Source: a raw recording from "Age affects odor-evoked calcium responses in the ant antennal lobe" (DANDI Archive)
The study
The authors image odour responses in the antennal lobe of living clonal raider ants (Ooceraea biroi), asking whether odour coding differs between young, nurse-like ants (about two weeks old) and older, forager-like ants (about two months old). Ants received one of five general odorants, one of two alarm pheromones, or paraffin oil solvent.

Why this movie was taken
It is one of many recordings in the collection, not chosen for what it shows. A 61-day-old worker received 48% ethanol, a general odorant, triggered from 2.4 to 7.4 s. GCaMP6s in Orco-positive olfactory sensory neurons reports calcium in their axons in the glomeruli. Right antennal lobe, two-photon; up is lateral, right anterior (the picture may be rotated or mirrored). Top row: mean of 4 planes 25-70 µm deep; bottom: 4 planes 85-130 µm deep; other glomeruli are missed. Left: fluorescence, contrast set per row. Right: dF/F against the first 3 volumes (dark grey no change, brighter a rise, black a fall). 40 volumes, 1.21 s apart, 0-47.18 s; 0.385 µm per pixel. Aligned in x and y only: depth shifts can cause flicker or mottling, and bleaching slow dimming.

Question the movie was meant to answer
Does calcium in the glomeruli change when ethanol is given to an older ant, and if so where, when and for how long?

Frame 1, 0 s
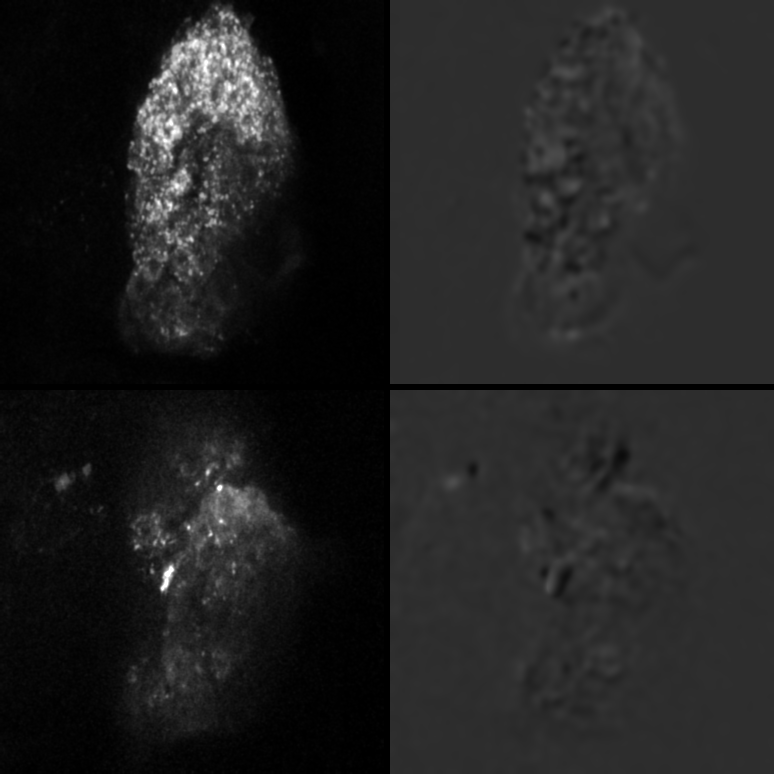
The antennal lobe is the ant's first olfactory relay, and at this point it is at rest, before the ethanol. Olfactory sensory neurons in the antenna each pair a tuning odorant receptor with the co-receptor Orco, forming an odour-gated cation channel. In insects generally, axons of neurons sharing a receptor converge on the same glomerulus, where they synapse onto projection neurons and local interneurons; clonal raider ants have roughly 500 glomeruli. Odour-driven spikes open voltage-gated calcium channels in the terminals, so GCaMP6s reports the input to each glomerulus, not the output of the lobe. The test is whether ethanol recruits a few glomeruli, many or none in this older worker.

Resting GCaMP6s fills the superficial axon terminals densely, most strongly in the lateral lobe, with a fainter medial end. The deeper planes hold a dimmer mass of neuropil plus scattered bright puncta and a short streak, possibly axon bundles or varicosities. This brightness reflects indicator amount and axon density as well as calcium, so it does not rank activity. dF/F is near zero, and no glomerulus-sized patch stands out. The paired light and dark spots beside bright structures fit slight tissue movement better than firing.

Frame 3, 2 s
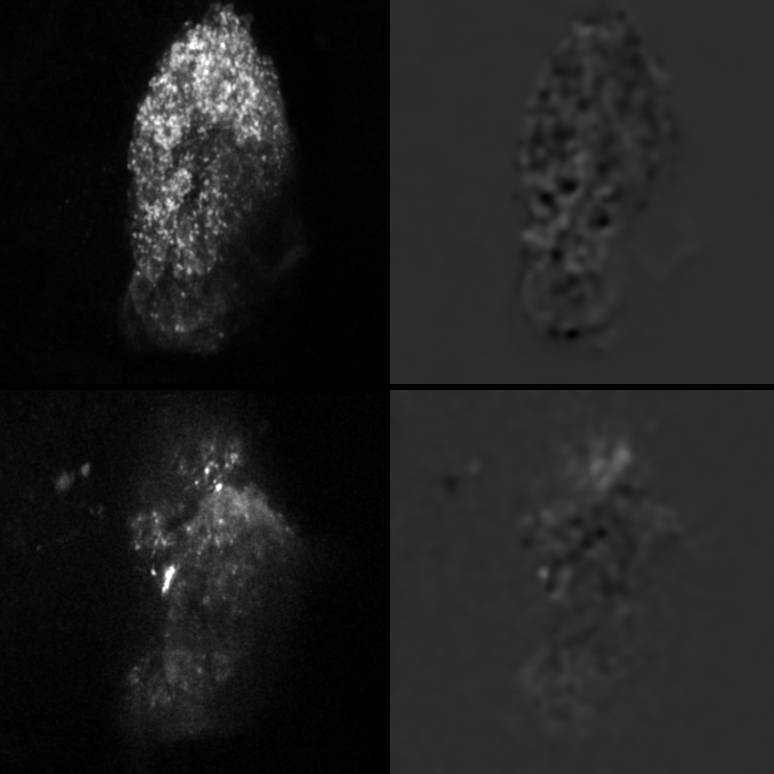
The antennal lobe is still effectively at rest. This volume falls at about 2.4 s, just as ethanol is triggered, and the vapour probably has not yet reached the antenna. Even once it does, receptor opening, spiking, calcium entry at the terminals and the GCaMP6s rise must all follow.

The deep axon clump at the lateral edge dims slightly at about 1 s and then brightens, the clearest change so far, but I would not call it an odour response. All three volumes define the baseline, so a rise in one is necessarily balanced by falls in the others. At the same moment the superficial neuropil breaks into fine light and dark mottling with no glomerular outline. Both changes fit the brain shifting a little in depth, perhaps with haemolymph pumping or muscle movement, so that different axons enter the planes. Spontaneous firing in that lateral clump remains possible. A real response should be sustained and fill a glomerulus.

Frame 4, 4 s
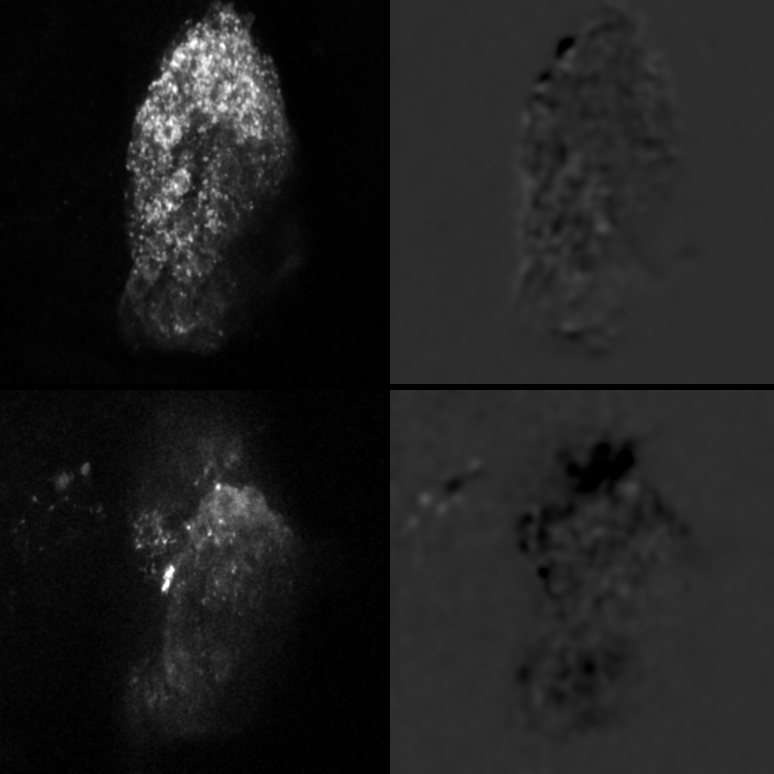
About a second after the ethanol trigger, the antennal lobe shows no convincing rise in terminal calcium; what the frames capture is probably the brain shifting in depth. The deep lateral axon clump, slightly bright at 2 s, now falls sharply, and in the raw fluorescence its individual puncta largely disappear. Meanwhile, a chain of fine puncta, probably axon varicosities, becomes clearer outside the lobe on its posterior side, and the deep medial neuropil loses some of its spots. Structures vanishing and appearing together suggest that different axons now lie in the planes.

Odour-driven inhibition of sensory neurons or their terminals could lower calcium, but it would not readily erase resting puncta while revealing others elsewhere. The loss also weakens the case for spontaneous firing in the clump. Movement by the ant as the odour starts could cause the shift, though no behaviour is visible. The superficial neuropil stays near baseline apart from dark spots at its lateral-posterior margin, so any ethanol response is absent, still developing or hidden.

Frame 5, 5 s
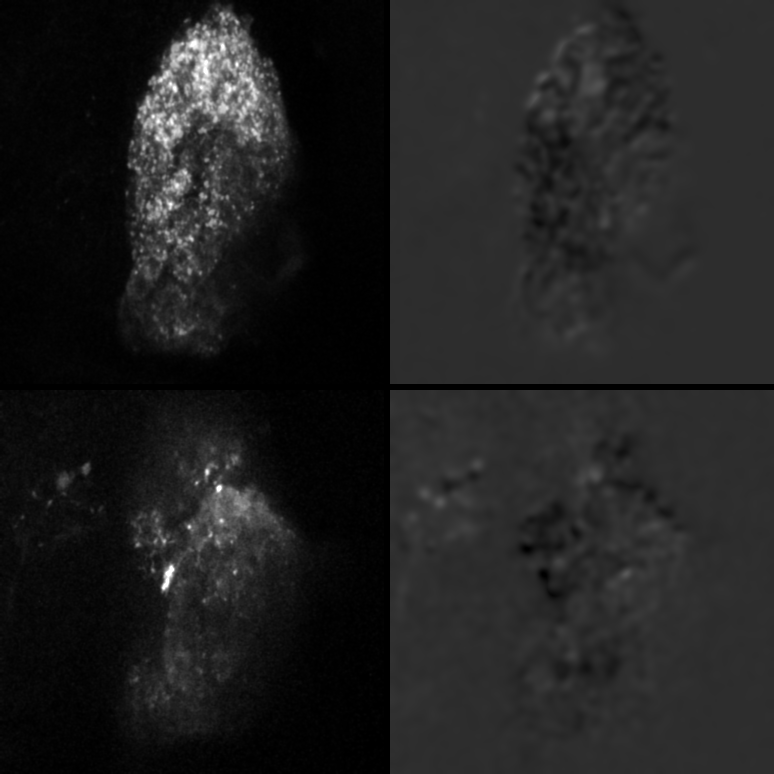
Terminals in the lateral superficial lobe probably begin to take up calcium about 2.4 s after the ethanol trigger, while the brain settles back towards its earlier depth. A smooth, roughly glomerulus-sized rise appears there, averaging about 11% above baseline while the rest of the superficial lobe sits slightly below it. No other area of that size rises even half as much, and movement would usually leave paired light and dark spots instead, so this looks like early calcium entry into one group of terminals. Vapour travel, receptor opening and spiking probably account for the delay. One volume is still thin evidence, and persistence in the same place would make it secure. The posterior half of the superficial lobe darkens in fine mottling, too patchy to read as suppression of particular glomeruli.

The deep lateral axon clump regains its puncta and most of its lost signal within one volume, while ethanol is still being commanded. Odour-driven inhibition would more likely have lasted, so this recovery strengthens the case for movement. The return is incomplete: axons along the deep posterior edge remain below baseline, and a thin dark rim now follows the anterolateral edge of the deep neuropil.

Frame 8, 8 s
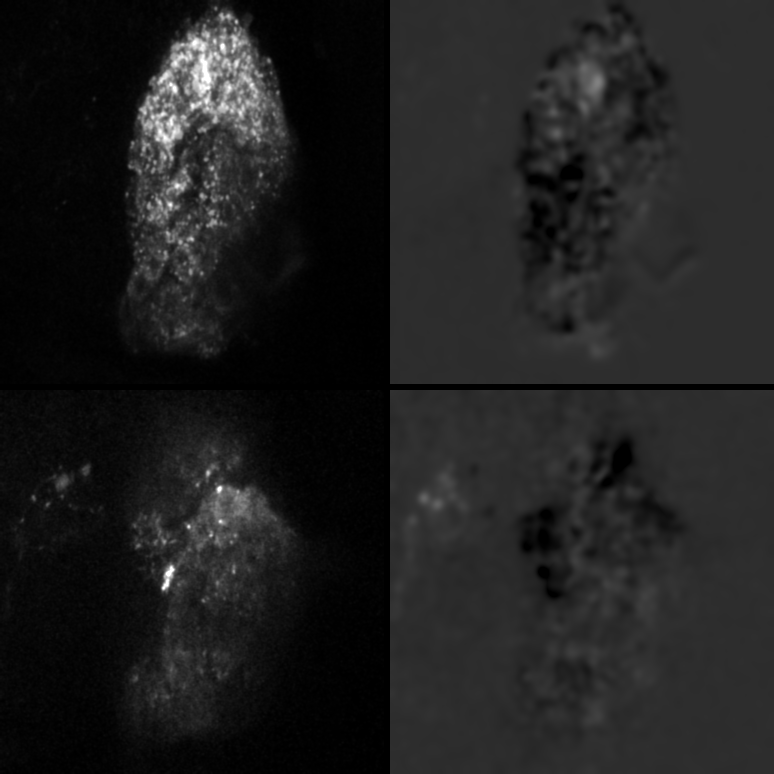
The ethanol response is now established: terminals in one lateral superficial patch have held raised calcium since early in the odour period. The rise seen at 5 s stays in place, more than doubles to about 24% by 6 s, reaches 27% at 7 s and is level within a few percent at about 8.5 s, when the same spot is also brighter in raw fluorescence. Most of the rise therefore came within two volumes while ethanol was still being commanded, and a plateau followed. The patch is about 19 by 10 µm, small enough for a single glomerulus or a few neighbours, so neurons sharing one ethanol-sensitive receptor, or a few, are probably firing steadily. The signal is still high roughly a second after the trigger ended, when vapour, spiking and indicator decay could all contribute.

A much fainter, smooth rise has also grown steadily at the superficial medial tip since about 5 s. It may be a second responding group of terminals, but its position at the edge of the lobe makes displacement possible. The brain also seems to shift in depth again, most clearly at 7-8 s. The deep lateral clump fades once more, and the posterior superficial neuropil darkens in coarse fragments as its puncta dim. Lateral inhibition onto terminals could add to this, but cannot be separated from movement. No rise like that of the lateral patch appears in the deep neuropil.

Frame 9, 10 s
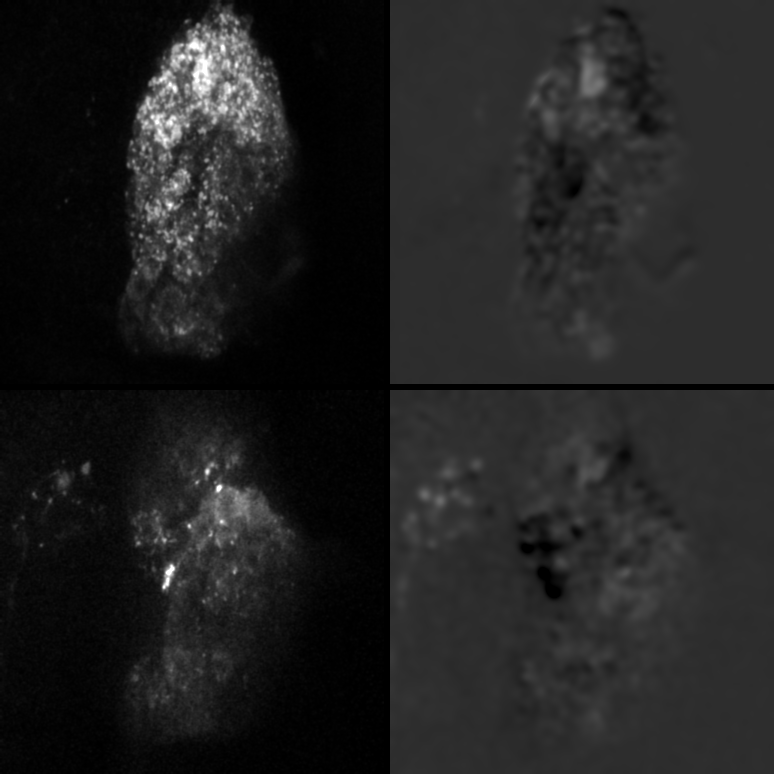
Terminals in the lateral patch keep their calcium at its highest level, about 29% above baseline, two seconds after the ethanol trigger ended, while the brain appears to move partly back towards its earlier depth. The deep lateral axon clump regains much of its lost signal and the posterior superficial neuropil darkens less, yet the patch stays in place with a clearer outline. A signal that outlasts the shift is harder to blame on movement, which strengthens the case for a response in one glomerulus or a few neighbours. Small areas just posterior and medial to it rise by about 10%, perhaps weaker neighbours. Lingering vapour, continued spiking and slow GCaMP6s decay could each sustain the signal.

The superficial medial tip, rising since 5 s, also reaches its strongest level here, roughly half above its dim resting fluorescence. It has followed nearly the same time course as the lateral patch, so it is probably a second, weaker response, although its position at the edge leaves movement possible. A weak rise appears in the deeper planes almost directly beneath the lateral patch. It may be the lower part of the same glomerulus or its out-of-focus light, but it borders a dark spot, so displaced axons remain possible. A broad, faint rise in the deep anterior neuropil is just as uncertain. Deep posterior axons remain dim while puncta outside the lobe stay bright, so realignment is incomplete.

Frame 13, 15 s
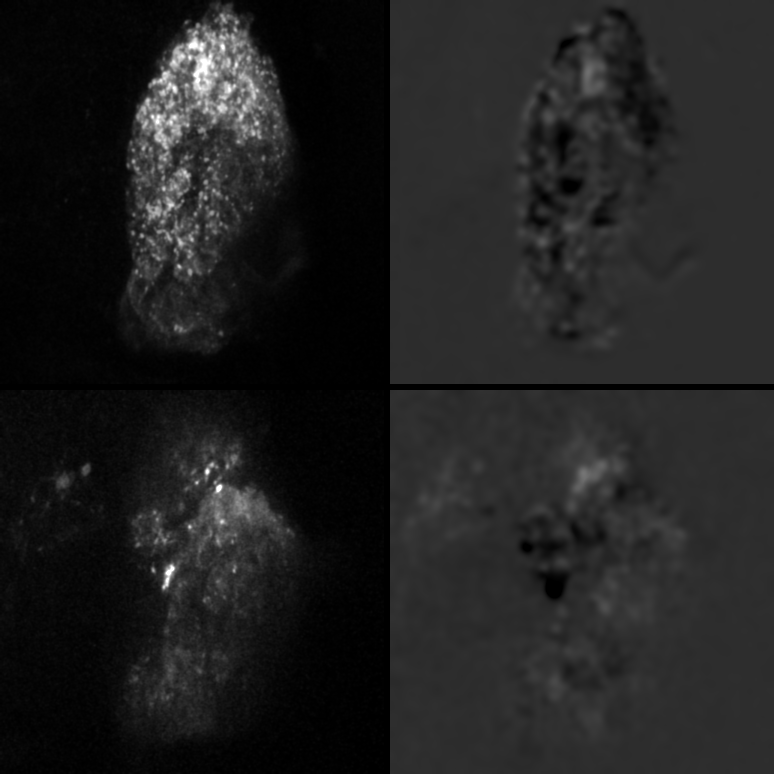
The responding terminals in the lateral patch are probably clearing their calcium. By about 14.5 s, seven seconds after the ethanol trigger ended, the superficial patch is still about 19% above baseline in the same place, two-thirds of its 10 s level and less evenly filled. Indicators of this family lose calcium at about 1-5 per second at 20 °C (PMC5138832), so GCaMP6s alone should have decayed sooner; lingering vapour or continued firing probably slows the decline, though tissue movement could also dim the patch. The superficial medial tip fades over the same seconds, to about a third of its peak, as a second, weaker group of responding terminals would.

The deeper rise beneath the lateral patch strengthens, most clearly at about 12 s, and persists. Its divergence from the superficial patch makes simple out-of-focus light, suggested at 10 s, less likely. It now forms an uneven chain overlapping the movement-prone lateral axon clump, so displaced axons are a strong explanation; a late calcium rise remains possible.

Axons outside the lobe return partly towards baseline while the posterior superficial neuropil darkens in sharper fragments, so the brain is probably tilting or deforming rather than simply returning. That movement also limits how firmly the edge signal at the medial tip can be read.

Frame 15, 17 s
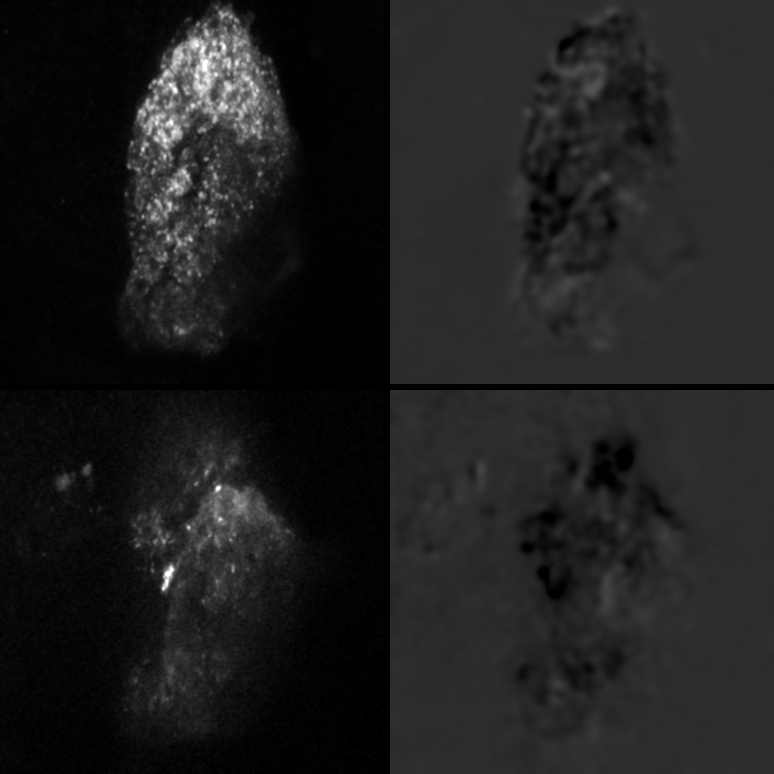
The lateral patch of terminals still holds some calcium at about 17 s, over nine seconds after the ethanol trigger ended, while another abrupt depth shift probably disrupts the deeper lobe. The superficial patch keeps declining, from about 19% above baseline at 14.5 s to 16% at 16 s and 10% at 17 s, and becomes less evenly filled. Calcium clearance probably continues, but the last and largest step coincides with the shift, so I would not read a decay rate from it.

The deep rise beneath the patch persists at 16 s, then gives way to strong darkening within one volume, as the lateral axon clump loses most of its bright puncta. GCaMP6s unbinding would normally be slower and would not erase resting puncta. The medial deep neuropil also darkens and a thin dark line follows the anterolateral edge, as at 5 s, consistent with tissue displacement. This further weakens a late calcium rise as the explanation for the deep signal, though movement could also have hidden a small one.

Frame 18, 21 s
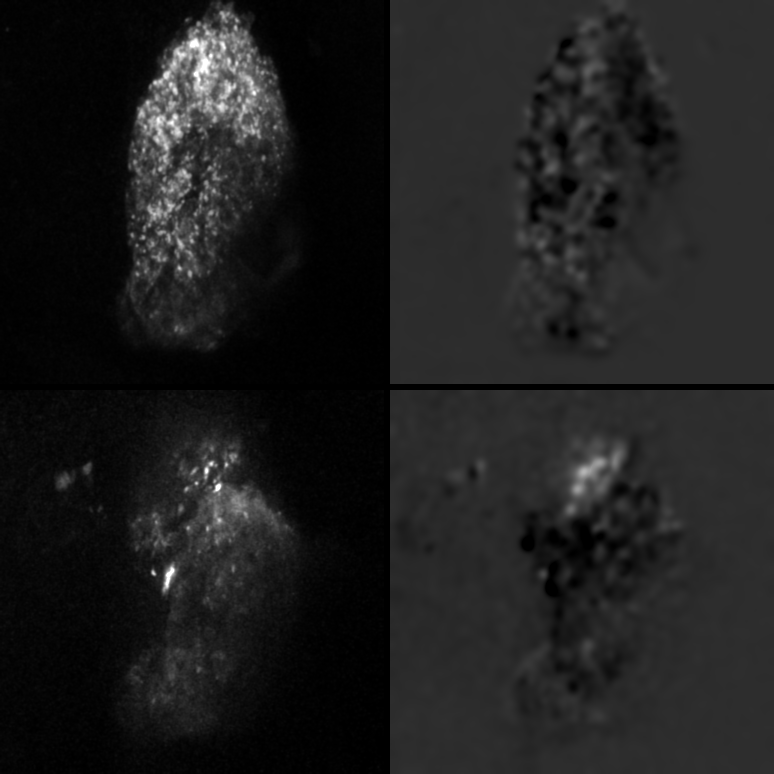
The brain shifts again, and the abrupt change at about 20.6 s is better explained by moving axons than by a second odour response. The deep lateral axon clump stays mostly below baseline through 19 s, then its resting puncta reappear within one volume and overshoot baseline as an oblique chain, while the adjoining deep neuropil darkens and the superficial lobe breaks into coarse light and dark fragments. A calcium burst in those axons could brighten them this fast, but it would not produce opposite changes across both depths, 13 s after the ethanol trigger ended. The chain resembles the deep rise at 12-16 s, making a late calcium signal there less likely still.

The superficial lateral patch holds a compact signal in the same place at 18-19 s, about 11-13% above baseline, so some terminals probably still carry raised calcium about 12 s after the trigger ended. At 20.6 s its outline breaks up among the fragments, but its average stays about 8% above baseline while the rest of the superficial lobe lies about 7% below. No other area of that size is as high, so the response is probably still present, though movement now distorts it.

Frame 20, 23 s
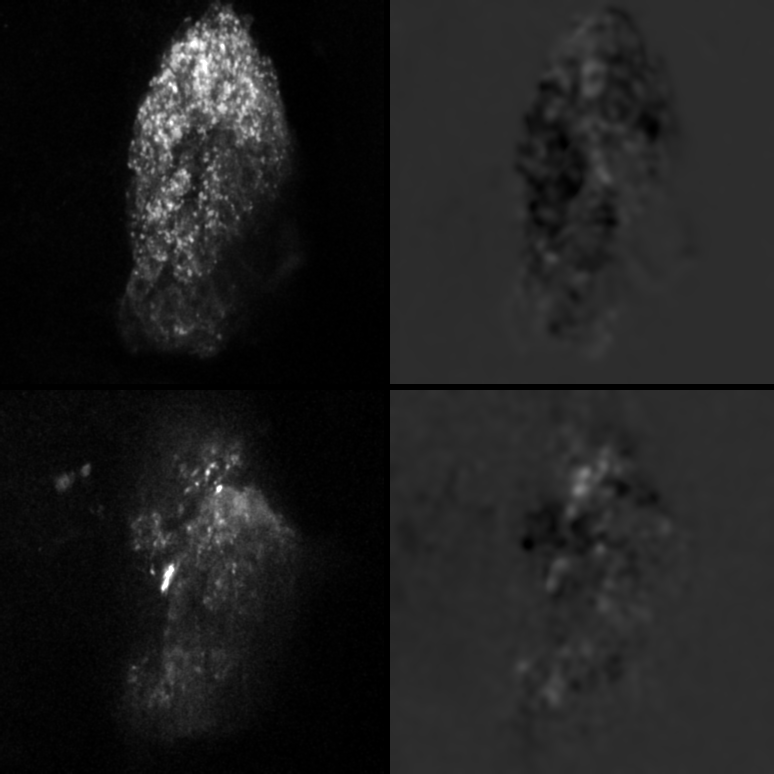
The antennal lobe holds its displaced position for one more volume, then relaxes much of the way back, which fits brain movement better than a new round of sensory firing. At about 21.8 s the deep lateral axon chain is still bright beside darkened neuropil. By 23 s both have weakened together, and the coarse fragments in the superficial lobe have given way to smoother mottling. Calcium clearance could dim the chain, but it would not restore the neighbouring neuropil in the same step. The return is incomplete: part of the chain stays bright, deep posterior axons stay dark, and the posterior superficial neuropil is again below baseline.

With the fragments gone, the lateral patch reappears, still about 9% above baseline while the rest of the superficial lobe averages about 9% below. The superficial axons match their resting pattern about as well here as at 5 s, and no other area of that size stands clearly above baseline, so depth displacement is an unlikely explanation. Some terminals therefore probably still carry ethanol-evoked calcium more than 15 s after the trigger ended, at a fraction of their peak.

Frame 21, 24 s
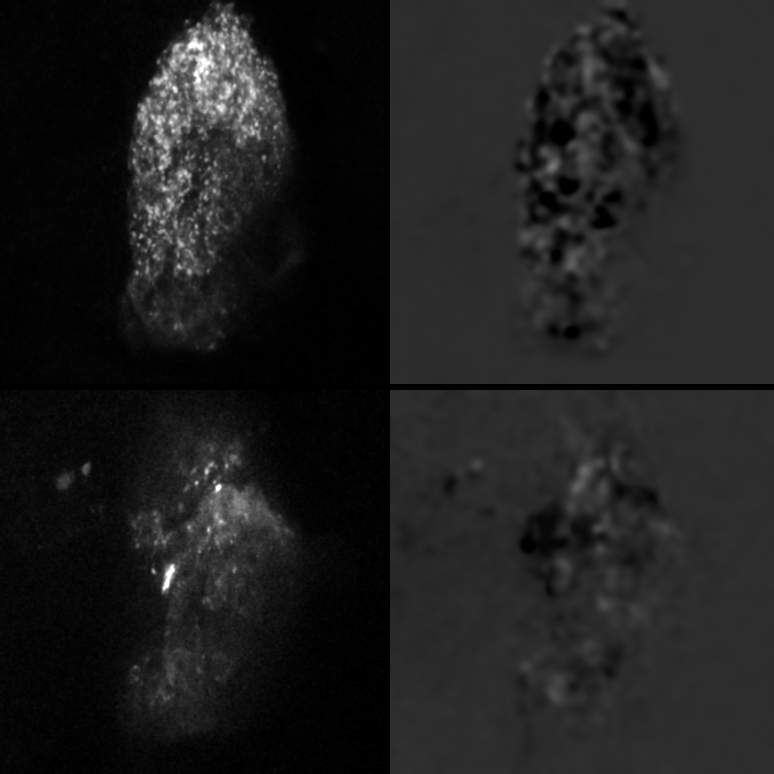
The brain moves again at about 24.2 s, nearly 17 s after the ethanol trigger ended, and I see no sign of renewed sensory firing. Within one volume the superficial axons go from smooth mottling back to coarse light and dark fragments, reaching from the lateral neuropil to the medial tip. The posterior half, broadly dim at 23 s, now holds rises and deep falls side by side, as expected when bright puncta leave some positions and enter others. Calcium entry or inhibition would be expected to follow glomerular outlines.

Unlike at 20.6 s, the deep lateral axon chain does not brighten but fades slightly, while the anterolateral deep neuropil darkens beside a thin bright arc. The two depths therefore probably deform differently rather than moving as one block. The lateral patch is broken into a narrower streak, but its average hardly changes from 23 s, about 8% above baseline against about 10% below in the rest of the superficial lobe. A calcium remnant that survives this disturbance is the likelier reading, though its shape can no longer be trusted.

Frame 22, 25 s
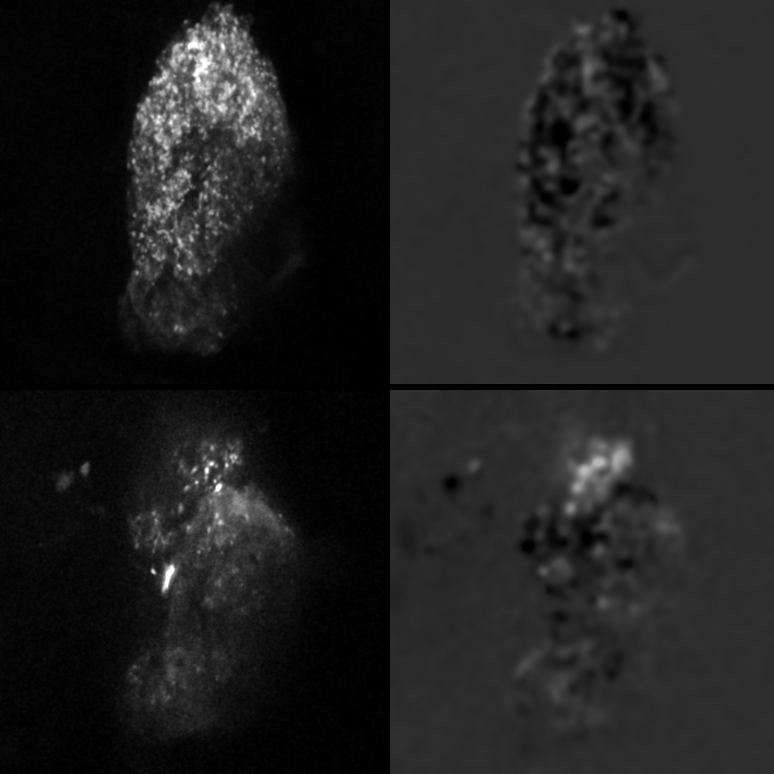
The deep lateral axons probably move back into the imaged planes at about 25.4 s, 18 s after the ethanol trigger ended. Within one volume the faded clump brightens strongly and its separate puncta sharpen in raw fluorescence, while the neuropil just medial to it stays dark in fragments and the dark anterolateral rim persists. Spontaneous firing could also raise calcium in these axons this quickly, and this rise alone does not exclude it. However, the same clump has repeatedly lost and regained resting puncta, which favours movement, and the long delay argues against a direct ethanol response.

The superficial axons change differently: their coarse light and dark fragments shrink into finer mottling, as if that level were settling back. At 20.6 s the clump brightened as the superficial fragments appeared, so the two depths are not tied to one rigid shift. The earlier lateral patch keeps a narrow bright streak and still averages about 10% above baseline, against about 9% below in the rest of the superficial lobe. Some ethanol-evoked calcium therefore probably remains there, although displaced axons may have shaped the streak.

